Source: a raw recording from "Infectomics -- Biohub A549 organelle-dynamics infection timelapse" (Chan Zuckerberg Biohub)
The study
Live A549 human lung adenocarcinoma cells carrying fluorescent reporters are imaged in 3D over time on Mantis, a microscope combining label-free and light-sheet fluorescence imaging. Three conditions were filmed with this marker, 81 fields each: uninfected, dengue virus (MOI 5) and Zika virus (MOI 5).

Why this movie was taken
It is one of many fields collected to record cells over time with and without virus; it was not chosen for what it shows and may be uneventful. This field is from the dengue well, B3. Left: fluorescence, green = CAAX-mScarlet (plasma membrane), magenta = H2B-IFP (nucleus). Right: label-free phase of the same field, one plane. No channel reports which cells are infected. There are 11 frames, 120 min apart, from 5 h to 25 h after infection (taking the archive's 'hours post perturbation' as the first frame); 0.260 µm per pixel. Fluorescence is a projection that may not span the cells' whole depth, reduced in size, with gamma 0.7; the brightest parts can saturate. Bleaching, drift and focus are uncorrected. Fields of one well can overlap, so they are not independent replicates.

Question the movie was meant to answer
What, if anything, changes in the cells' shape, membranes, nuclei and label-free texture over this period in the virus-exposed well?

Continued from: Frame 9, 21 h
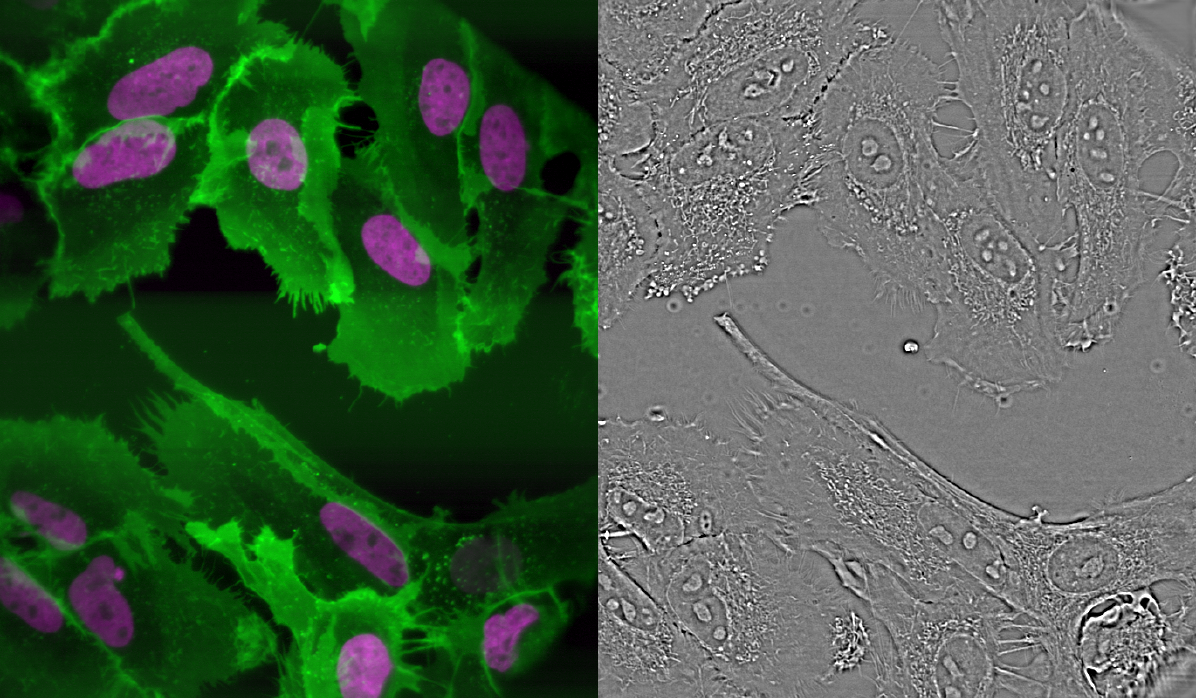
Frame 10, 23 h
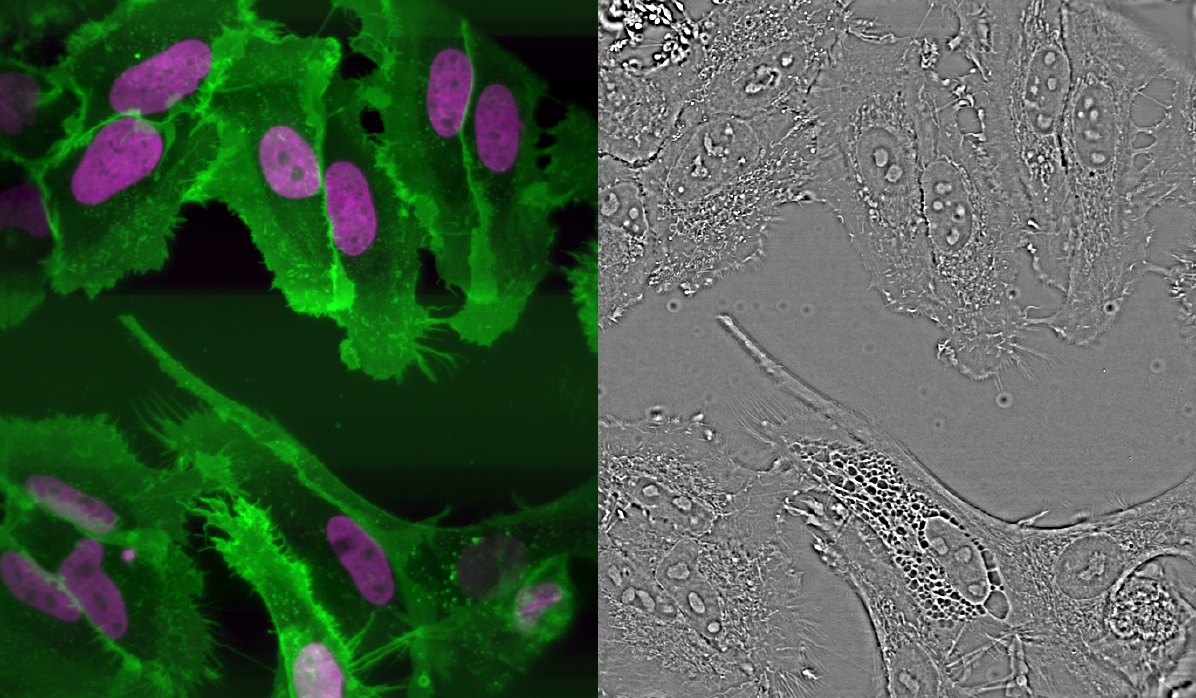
The long cell along the concave edge has undergone the first striking cytoplasmic change here: in phase, a honeycomb of large vacuoles fills the granular region around its nucleus, which was not vacuolated at 21 h. CAAX-mScarlet does not outline them, which argues against newly internalised plasma membrane and favours swollen ER or mitochondria, though dim label could be missed. Its H2B nucleus stays oval with nucleolar gaps and its taut edge holds, so the cell has not collapsed. Flavivirus infection can cause ER-derived vacuolation, best described for Zika [PMC6971992]; dengue is therefore plausible, and in A549 cells it triggers ER stress signalling by about 24 h [PMC2045667], but osmotic, metabolic or light stress could do the same. The punctate neighbour remains unvacuolated.

At the lower right, H2B within the persistent coarse body is folded and covers about half its 19 h area, making death more likely than mitosis. A second coarse, high-contrast mass has appeared above the upper-left group. The small bright H2B body now lies clear of the budded nucleus, which stays smooth, as expected of a micronucleus remnant. The arm-bearing cell has narrowed, with spiny margins. Above, the lower daughter has drawn in, trailing retraction fibres, and its nucleus now abuts the bridging cell along a straight border.

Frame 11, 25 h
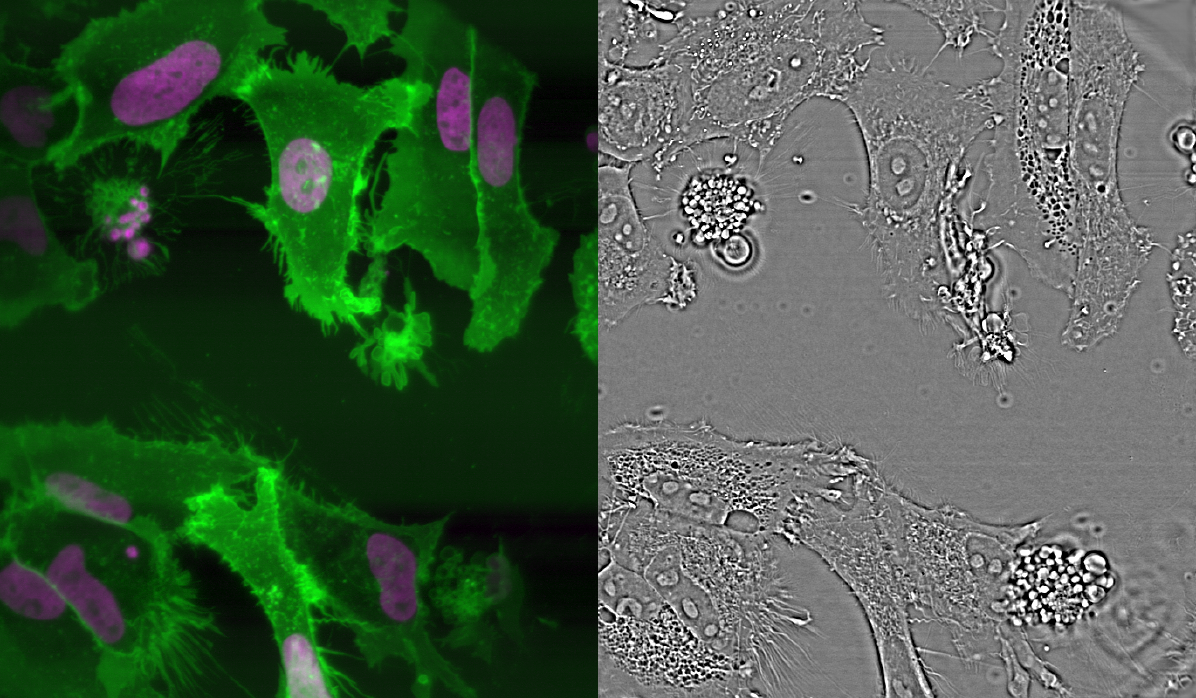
Cell death and vacuolation now affect several cells at once. The lower of the two upper-left cells has probably undergone apoptosis: its smooth nucleus is gone, and in its place is a rounded, blebbed body holding separate H2B globules, ringed by retraction fibres. The lower daughter has also collapsed, leaving balloon-like CAAX-mScarlet blebs and shrivelled debris with almost no H2B; it is probably dead, though its chromatin may lie outside the projection. The bridging cell keeps its intact nucleus.

Fresh vacuoles fill the lower daughter's sister, the upper daughter, and both presumed sisters of the lower-left division, again around intact nuclei and without clear CAAX outlines. This supports swollen internal organelles. The budded cell between the lower-left sisters is unvacuolated.

The long cell has lost its process, leaving faint membrane traces, but has probably survived: a nucleus of matching position, size and H2B level remains in granular cytoplasm, so its vacuoles may have resolved. Beside it a coarse, blebbed body has replaced the punctate cell, whose dim H2B has shrunk to a remnant about a sixth of its former area; this cell has probably died. The condensed lobed nucleus is no longer seen.

Late dengue cytopathic effect is plausible. Three uninfected fields from another well showed no such vacuolation up to 25 h, but without an infection marker, and with one well per condition compared, light or culture stress remains possible.

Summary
These A549 cells hold and remodel a sparse epithelial sheet by pushing out ruffled, spiny lamellae, keeping adhesions and leaving retraction fibres as they withdraw. From 5 to 21 h motility dominates. One upper cell rounded at 9 h and was two flat daughters by 11 h, which re-entered the mother's footprint by 13 h; a division near 7 h is probable and one between 17 and 19 h very probable, though neither mitosis was caught. The upper cells closed ranks at 15-17 h, then loosened their contacts at 19-21 h. Below, a long cell kept a taut concave edge, probably under actomyosin tension.

The system changed late. A lower-right cell rounded at 21 h and its H2B area had halved by 23 h, when the long cell filled with vacuoles. By 25 h the upper daughter and both lower-left sisters were vacuolated around intact nuclei, an upper-left cell had become a blebbed body with separate H2B globules, probably apoptotic, the other upper daughter had collapsed into ballooned membrane, and the punctate cell had probably died. The long cell itself appears to have lost its vacuoles and survived. These fit late cytopathic effect, but also general stress.

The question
Largely answered for what changes, not for why. Through 19 h, cell shape and CAAX-mScarlet margins change mainly through crawling, spreading and division, and most nuclei keep interphase texture with nucleoli. Phase texture then changes most, with large perinuclear vacuoles at 23 and 25 h, and at 25 h blebbing, membrane collapse and fragmented, shrunken or missing H2B indicate probable death of at least three cells. Three uninfected fields from another well kept crawling, and one of them contained mitotic cells, with no such vacuolation up to 25 h; a separate field of this dengue well did develop vacuolated cells at 23-25 h. The change is therefore associated with the dengue well. That dengue causes it is not shown: infection is unmarked, only one well per condition was compared, Zika was not examined, and sampling is every two hours.

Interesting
1. Vacuoles appear within two hours around intact nuclei, without clear CAAX outlines. They may be swollen ER or mitochondria, and ER-derived vacuoles are known from Zika infection [PMC6971992]; moderately sure they are not plasma-membrane-derived. The long cell was vacuolated at 23 h but its probable nucleus lay in granular cytoplasm at 25 h, so the state may be reversible. The probably apoptotic upper-left cell showed no such vacuoles at 23 h, so vacuolation need not precede death, unless it came and went between frames. Test with ER and mitochondrial markers, faster imaging, then dengue NS3 or double-stranded RNA staining in the same cells, against uninfected wells.

2. One cell keeps CAAX-bright puncta and a dim H2B nucleus from 5 h through 23 h, then is replaced by a blebbed body with a small dim H2B remnant. It could have expanded endolysosomes and low reporter expression; the persistence is clear, death is probable, its cause unknown. Test with LAMP1 or Rab7 labelling, full-depth H2B imaging and lineage tracking.

3. The lower-left budded nucleus has a separate H2B-dim sphere, about 5 µm wide, from 5 to 13 h. From 15 h a body about half as wide and far brighter sits there, and it lies clear of the nucleus at 23 and 25 h. This fits a micronucleus that ruptured and collapsed; moderate confidence. It was present at 5 h, and such rupture is common in cancer cells [PMC8080619], so it need not involve virus. Test with frequent 3D imaging, lamin and cGAS staining and micronucleus counts with and without virus.

